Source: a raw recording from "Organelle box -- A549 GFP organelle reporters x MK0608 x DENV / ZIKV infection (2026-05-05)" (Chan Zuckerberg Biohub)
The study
Live human A549 lung adenocarcinoma cells, each well carrying one GFP organelle marker and one mCherry virus reporter, are imaged with dengue virus, Zika virus or no infection, and with MK0608 (an inhibitor of viral genome replication) or its solvent DMSO.

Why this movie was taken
It is one of 16 fields of well C2, uninfected with DMSO, a control condition; fields may overlap and are not independent replicates. It was not chosen for what it shows and may be uneventful. Top left: GFP-TOMM20, mitochondrial outer membrane. Top right: label-free phase, one plane. Bottom left: mCherry pAL40, a dengue infection sensor; from general knowledge, such sensors are anchored in the endoplasmic reticulum and move into the nucleus once cut by the viral protease. Bottom right: merge, GFP green, mCherry magenta. Spinning-disk confocal, 0.353 µm per pixel. Only four frames, at 0, 6, 12 and 18 h after the first, so cells can move, divide or detach unseen. GFP is a maximum projection that may not span the cells' whole depth. Fluorescence is reduced in size, with fixed contrast and gamma 0.7; the brightest parts can saturate. No bleaching, drift or focus correction was added.

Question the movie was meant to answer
Without virus and with vehicle only, what do the mitochondria, the sensor signal and the cells look like over 18 h, and does anything change?

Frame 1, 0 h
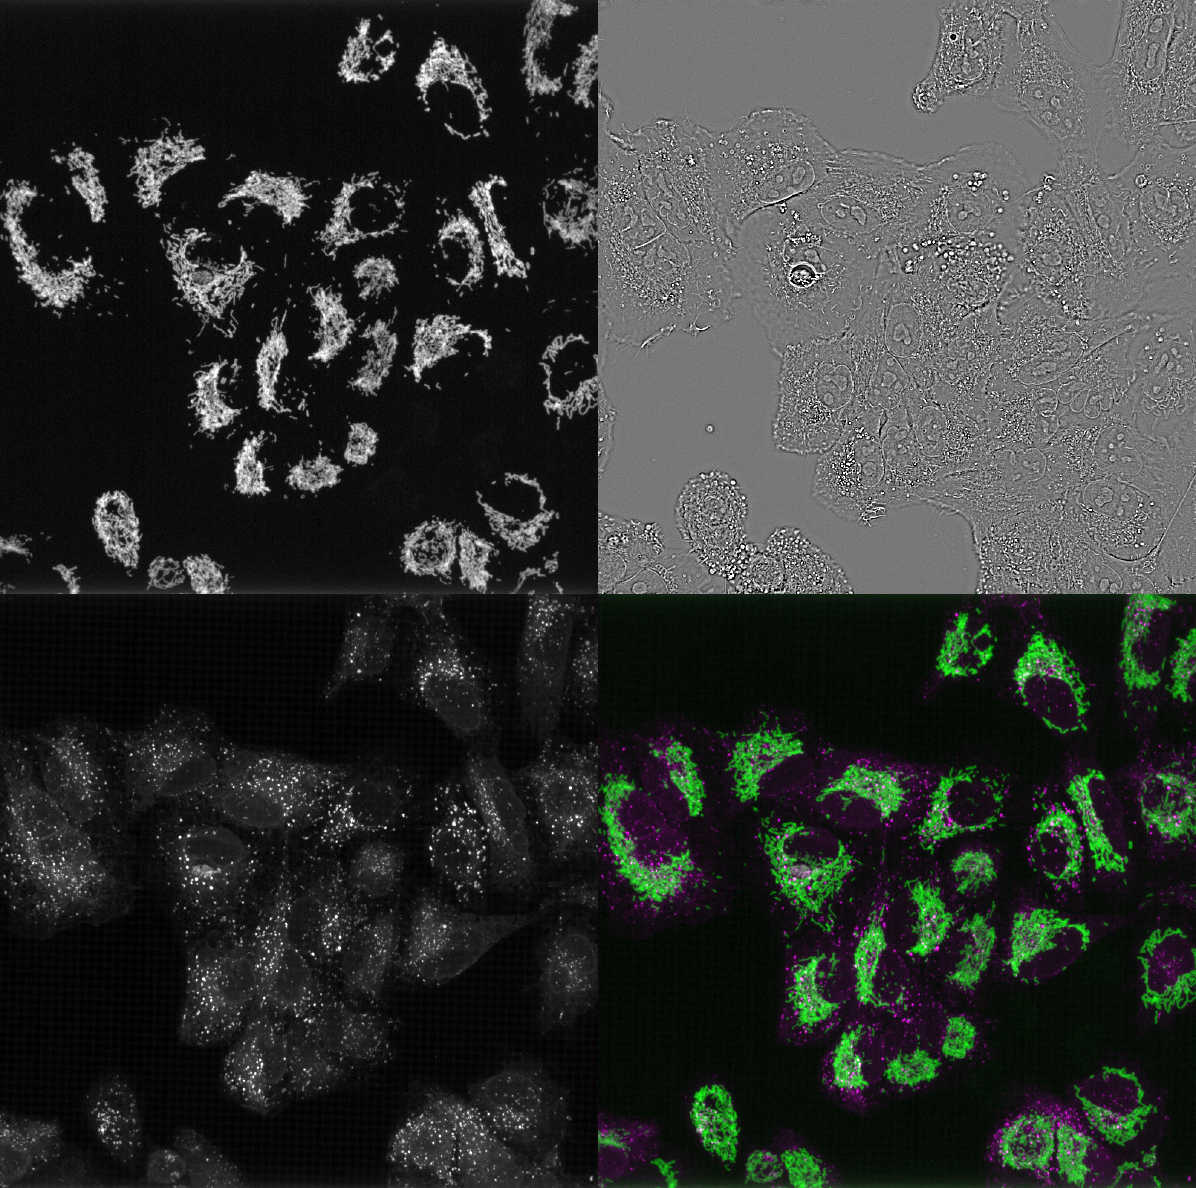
These A549 cells are an epithelial-like lung carcinoma line, growing here as a not yet confluent sheet. Two bare gaps take up about a quarter of the field; elsewhere cells touch, including a patch beside the lower gap where cells carry neither reporter and so look like empty space in fluorescence. GFP-TOMM20, part of the import complex on the mitochondrial outer membrane, outlines a network whose shape reflects fusion, fission and transport along microtubules. The pAL40 sensor should stay tethered outside the nucleus until dengue protease cuts it, as in a similar ER-anchored reporter (PMC9640912). With neither virus nor inhibitor, this well shows what the cells and reporters do on their own, including any false sensor activation.

The cells look attached and mostly well spread, with thin lamellae at the free edges. A few across the lower gap are more compact and granular. One large cell seems to hold two or three nuclei pressed together, or one deeply cleft nucleus. Most mitochondria form dense tubular networks, often a crescent on one side of the nucleus, with short separate pieces farther out. There is no widespread fragmentation.

The sensor gives a cell-wide haze, fine rims around nuclei as expected for ER and nuclear envelope, and many cytoplasmic puncta. Nuclei are dim to moderate and none stands out as filled. The puncta do not trace the mitochondria; they are probably lysosomes, where mCherry resists proteases (PMC10085801), or sensor aggregates. One cell holds a refractile body about 10 µm wide pressed against its nucleus, with granular contents, a clear crescent to one side and a patch in both fluorescent channels: possibly an engulfed cell or debris in a large degradative vacuole, with autofluorescence possible.

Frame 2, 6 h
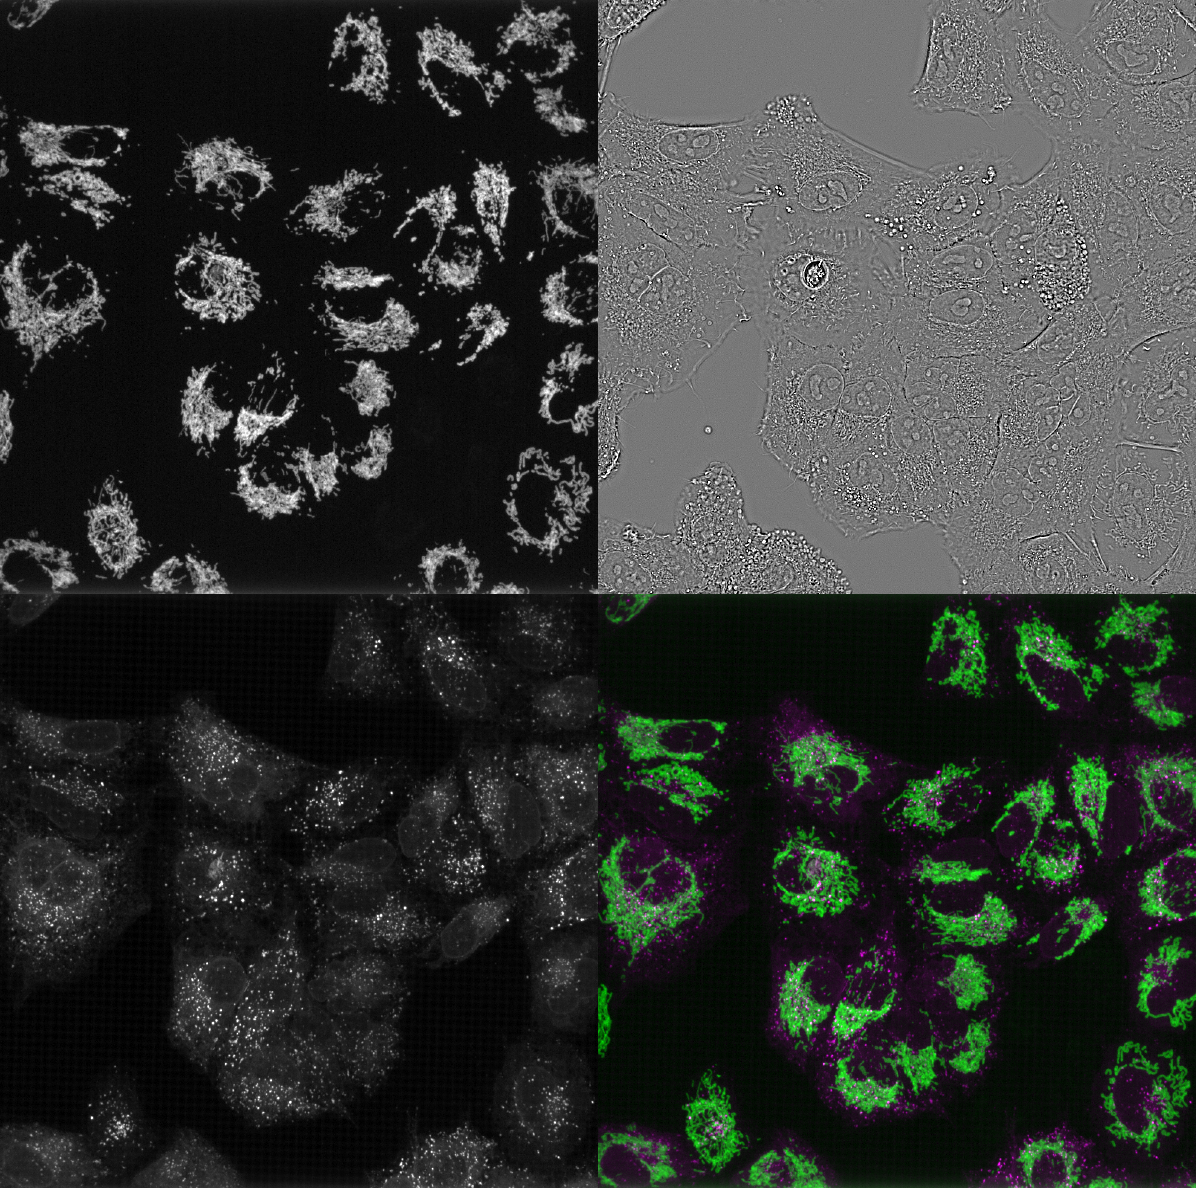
The sheet is reorganising and starting to close its gaps while staying attached: bare substrate has fallen from about 27% to 20% of the field, and the narrow space that parted the group above from the rest has sealed at one end. Cells have shifted past one another and changed outline. At the free upper edge the broad lamella seen at 0 h has given way to a narrower, granule-rich protrusion flanked by concave edges. Crawling driven by actin and by turnover of adhesions is the likely cause, though six hours between frames makes many individual cells hard to match, and divisions could have gone unseen. The compact, granular cells across the lower gap remain attached, and one looks somewhat flatter, so they were probably not dying.

Mitochondria have been rearranged with their cells but remain tubular. In one cell near the lower gap, nearly parallel tubules extend from a dense cap, probably along microtubules. Nothing suggests a general shift toward fission.

Sensor puncta persist, somewhat dimmer, and nuclear signal is no higher than at 0 h, so there is no sign of false activation. The refractile body also persists beside its nucleus. Its granular contents now sit more centrally, and its patch is about a quarter weaker in the sensor channel and a fifth weaker in TOMM20; slow degradation, bleaching or a change of orientation could explain that.

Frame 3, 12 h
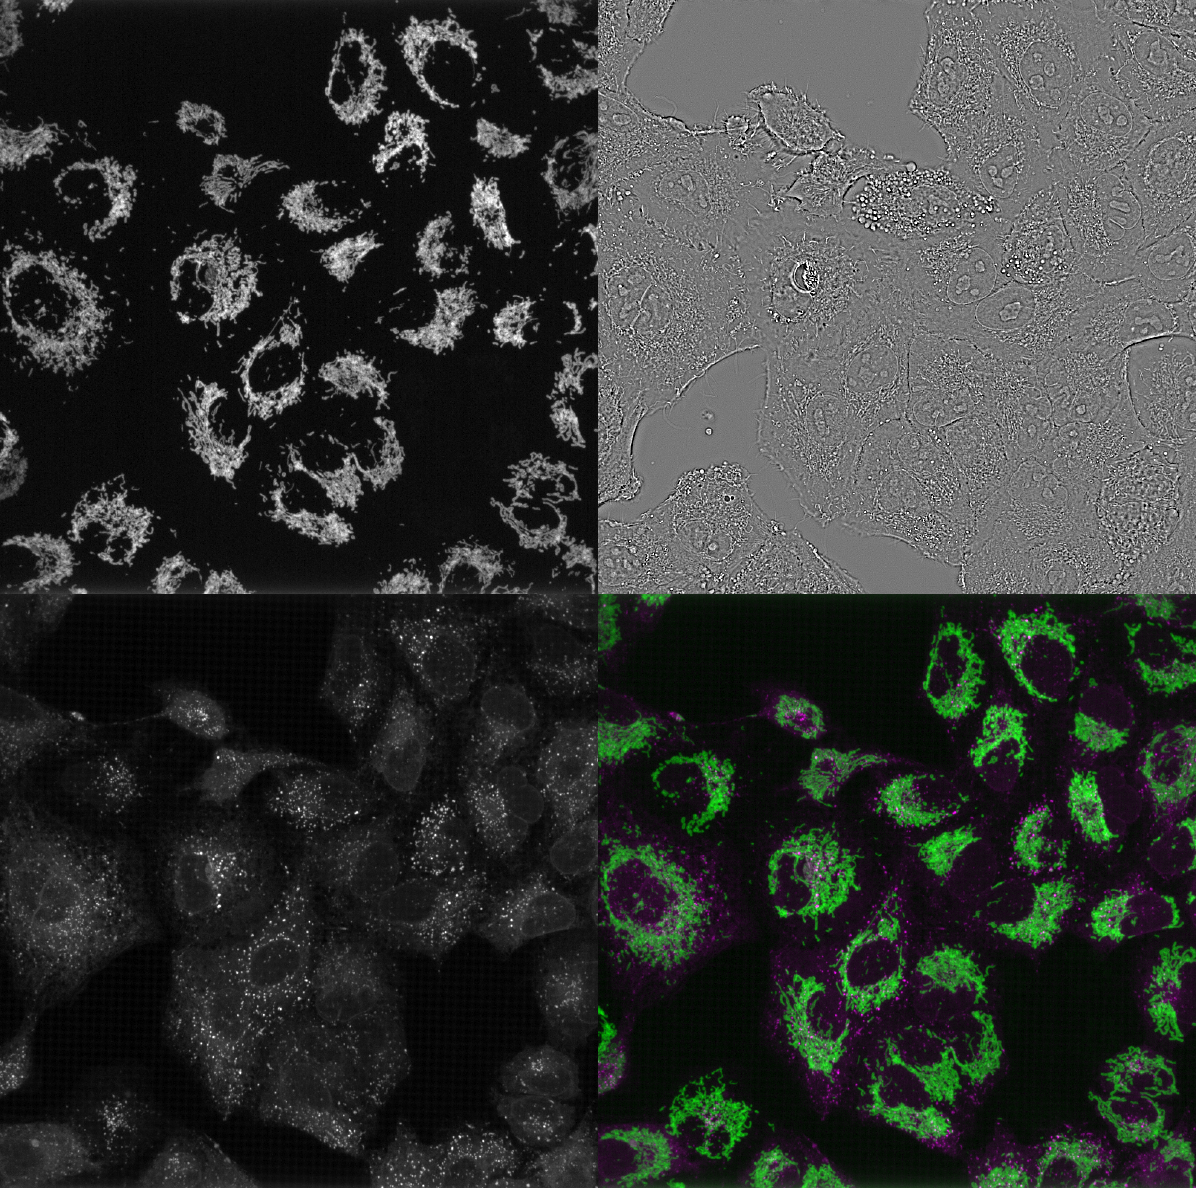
The sheet keeps remodelling, and bare substrate falls to about 14% of the field. The biggest change is at its free upper edge. The broad cell that reached into bare space at 6 h no longer holds that shape, and two small, raised cells with compact mitochondrial networks now lie near its place. Both have weaker TOMM20 and stronger sensor haze than their neighbours, which fits sister cells after an unseen division, though retraction or arrival of neighbours is also possible. One trails a thin strand carrying sensor signal, probably a retraction fibre. Beside them, a cell packed with refractile granules has drawn in.

Near the lower right, the broad cell of 6 h, with its single large nucleus, has been replaced by two granular, compact cells that meet along a straight border. Each has its own smaller nucleus and mitochondrial ring, so a division within these six hours is the likely cause.

The compact cell across the lower gap has flattened and its mitochondria have opened out, strengthening the case against death. The cell that had parallel tubules probably now has a ring around its nucleus, so mitochondria have redistributed without general fragmentation.

Sensor puncta persist but are clearly dimmer, while the cell-wide haze is unchanged, so turnover or dilution fits better than simple bleaching, which should dim both. No nucleus stands out as filled. The refractile body's contents again sit to one side, leaving a clear crescent as at 0 h, and its patch keeps weakening in both channels, consistent with continued degradation.

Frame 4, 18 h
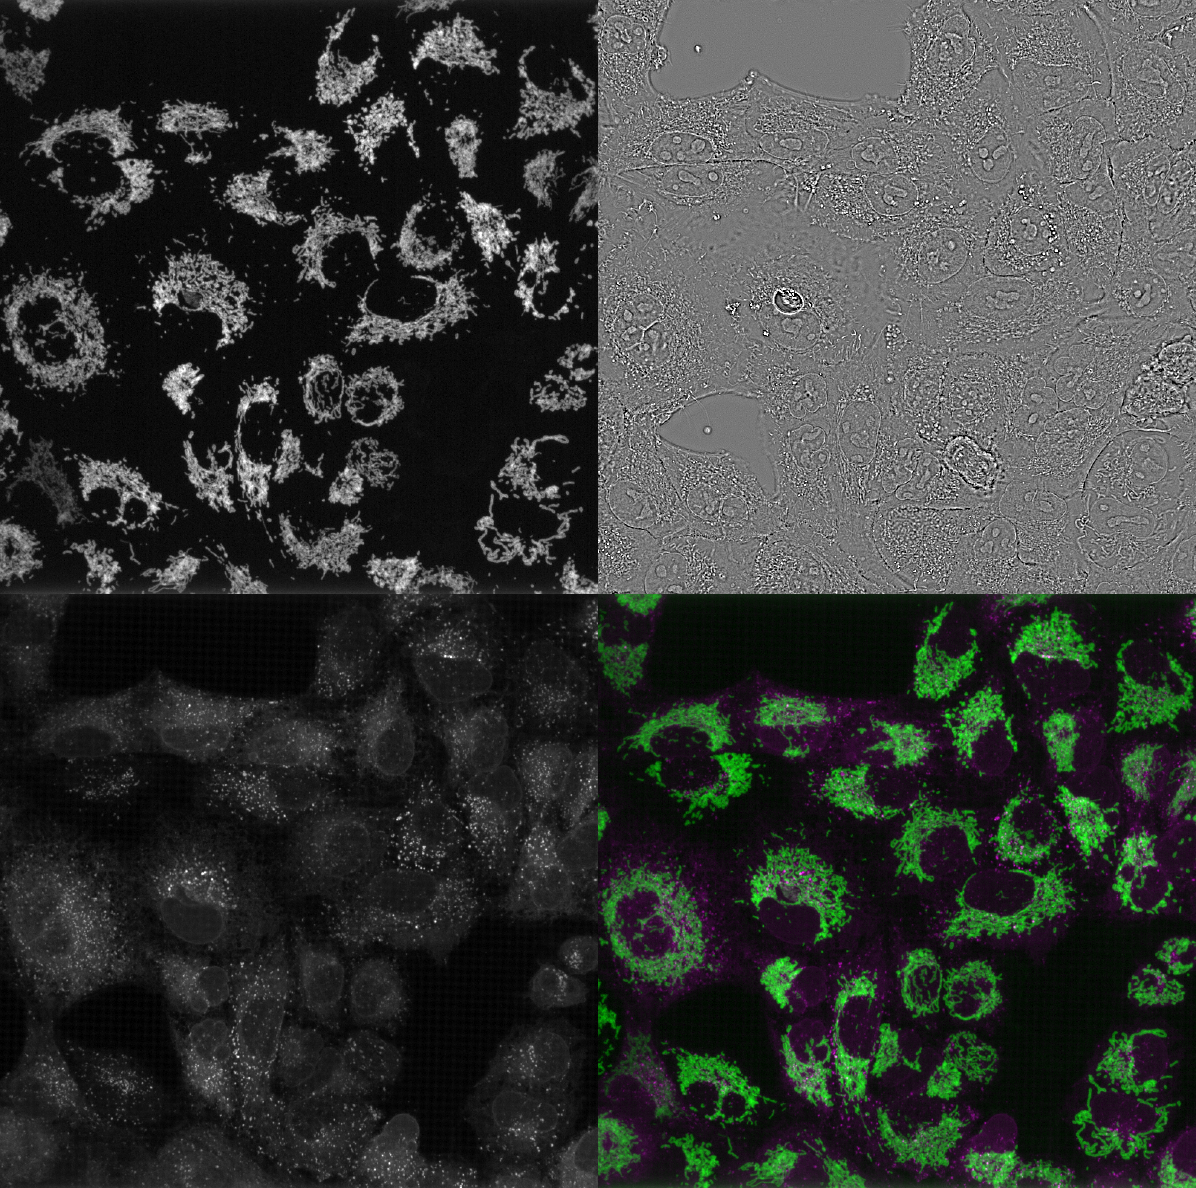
The cells are closing gaps in their sheet and packing in more neighbours, as healthy, still-dividing A549 cells would; bare substrate is down to about 7% of the field. The strand is gone from the upper edge, and the two small exposed cells have probably respread there: stretched cells with a similarly strong sensor haze now line a margin of two smooth, concave arcs. In other epithelia concave edges tend to advance by actin purse strings (PMC12527913); actin is not visible here. The lower gap has shrunk from roughly 2,300 to 500 µm² as cells spread or moved in.

Small paired cells with matching mitochondrial rings have appeared centrally, probably daughters of an unseen division. The lower-right pair has flattened, its mitochondria opening into long tubules, which fits post-mitotic spreading. At the right edge two compact, granular cells, each apparently with its own nucleus, lie where one spread cell lay at 12 h, so they too are probably new daughters. A compact, refractile cell near the former lower gap could be dividing or detaching.

Mitochondria remain tubular. Sensor puncta persist but are dimmer again. Several nuclei carry a diffuse haze, as they have since 0 h and at much the same level; the most conspicuous, at the lower margin, is still dimmer than its own cytoplasm. This is baseline, probably ER above and below the nucleus or a little untethered reporter, and not activation. The refractile body persists at similar size, a clear crescent still beside its contents. Its patch has about halved since 0 h in both channels, which favours slow degradation, though bleaching may contribute.

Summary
A549 cells form an adhesive, crawling sheet in which each cell repositions its mitochondria as it moves, spreads and probably divides. At 0 h about a quarter of the field was bare substrate; the share fell to about 20%, 14% and 7% at 6, 12 and 18 h. By 6 h cells had shifted past one another, and one reached into the upper gap. At 12 h two small cells, one trailing a strand, lay near its place. By 18 h stretched cells, probably including those two, lined a concave margin there.

Mitochondria marked by TOMM20 stayed mainly tubular, changing between crescents, caps and rings around nuclei; transport along microtubules probably contributes. The clearest sign of division is a broad cell at 6 h replaced by two cells at 12 h that flattened by 18 h; further pairs at 18 h suggest more. One compact, refractile cell at 18 h remains unexplained.

The pAL40 sensor stayed as a haze with nuclear rims and cytoplasmic puncta. The puncta lost about two-thirds of their summed signal above a fixed level, while the haze did not fall. Nuclear haze was moderate and steady. One cell kept a refractile body throughout.

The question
The movie answers this partly. All four frames show attached cells with tubular mitochondria and no general fragmentation or widespread death, while cell shape, position and packing changed. No sampled nucleus filled with sensor: nuclear signal stayed level from 0 to 18 h, and the most conspicuous nucleus was dimmer than its own cytoplasm. That moderate level is the virus-free baseline, probably from ER above and below the nucleus or a little free reporter. Puncta also dimmed, by roughly 30 to 55%, in two other fields of this well and two of the uninfected MK0608 well, so this is not peculiar to this field or to vehicle. A steady haze argues against simple bleaching or focus loss and favours turnover or dilution, but none is excluded. Six-hour gaps hide divisions, detachment and mitochondrial dynamics. There is no untreated well for comparison, so the movie cannot show whether DMSO itself has an effect.

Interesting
1. Some cells appear to lack both reporters. Beside the reporter-positive cells that border the lower gap, phase shows cells with nuclei where TOMM20 and sensor are nearly absent, in all four frames; they cover about 5 to 6% of the field. They may be silenced or unmodified cells, in which infection would go unscored. I am confident of the absence, less of the cause; a nuclear stain with antibodies to GFP and mCherry would test it.

2. One cell rich in refractile granules near the upper right also has bright sensor puncta in every frame, but the puncta mostly lie between the granules, not on them, and across the field granule-rich areas hold at most modestly more puncta. The granules may therefore be lipid droplets, with the sensor in separate lysosomes. Confidence is low on identity, since phase shows only one plane. LysoTracker, LAMP1 and neutral lipid staining would separate these.

3. The refractile body lasts 18 h beside a nucleus that bends around it, while its patch about halves in both channels. A host nucleus bent round a vacuole is typical of cell-in-cell structures (PMC7563411), so a slowly degraded engulfed cell is plausible, a large vacuole with debris possible. Persistence is clear; identity is uncertain. Faster z-stacks with LAMP1, membrane and DNA labels would test it, with unlabelled cells as autofluorescence controls.

4. One large cell keeps two or three apposed nuclei, or one deeply cleft nucleus, in all frames, with mitochondria in the cleft at 6 to 18 h. Failed cytokinesis or fusion could produce it. Presence is clear, origin unknown; DNA and lamin labels would settle the number.

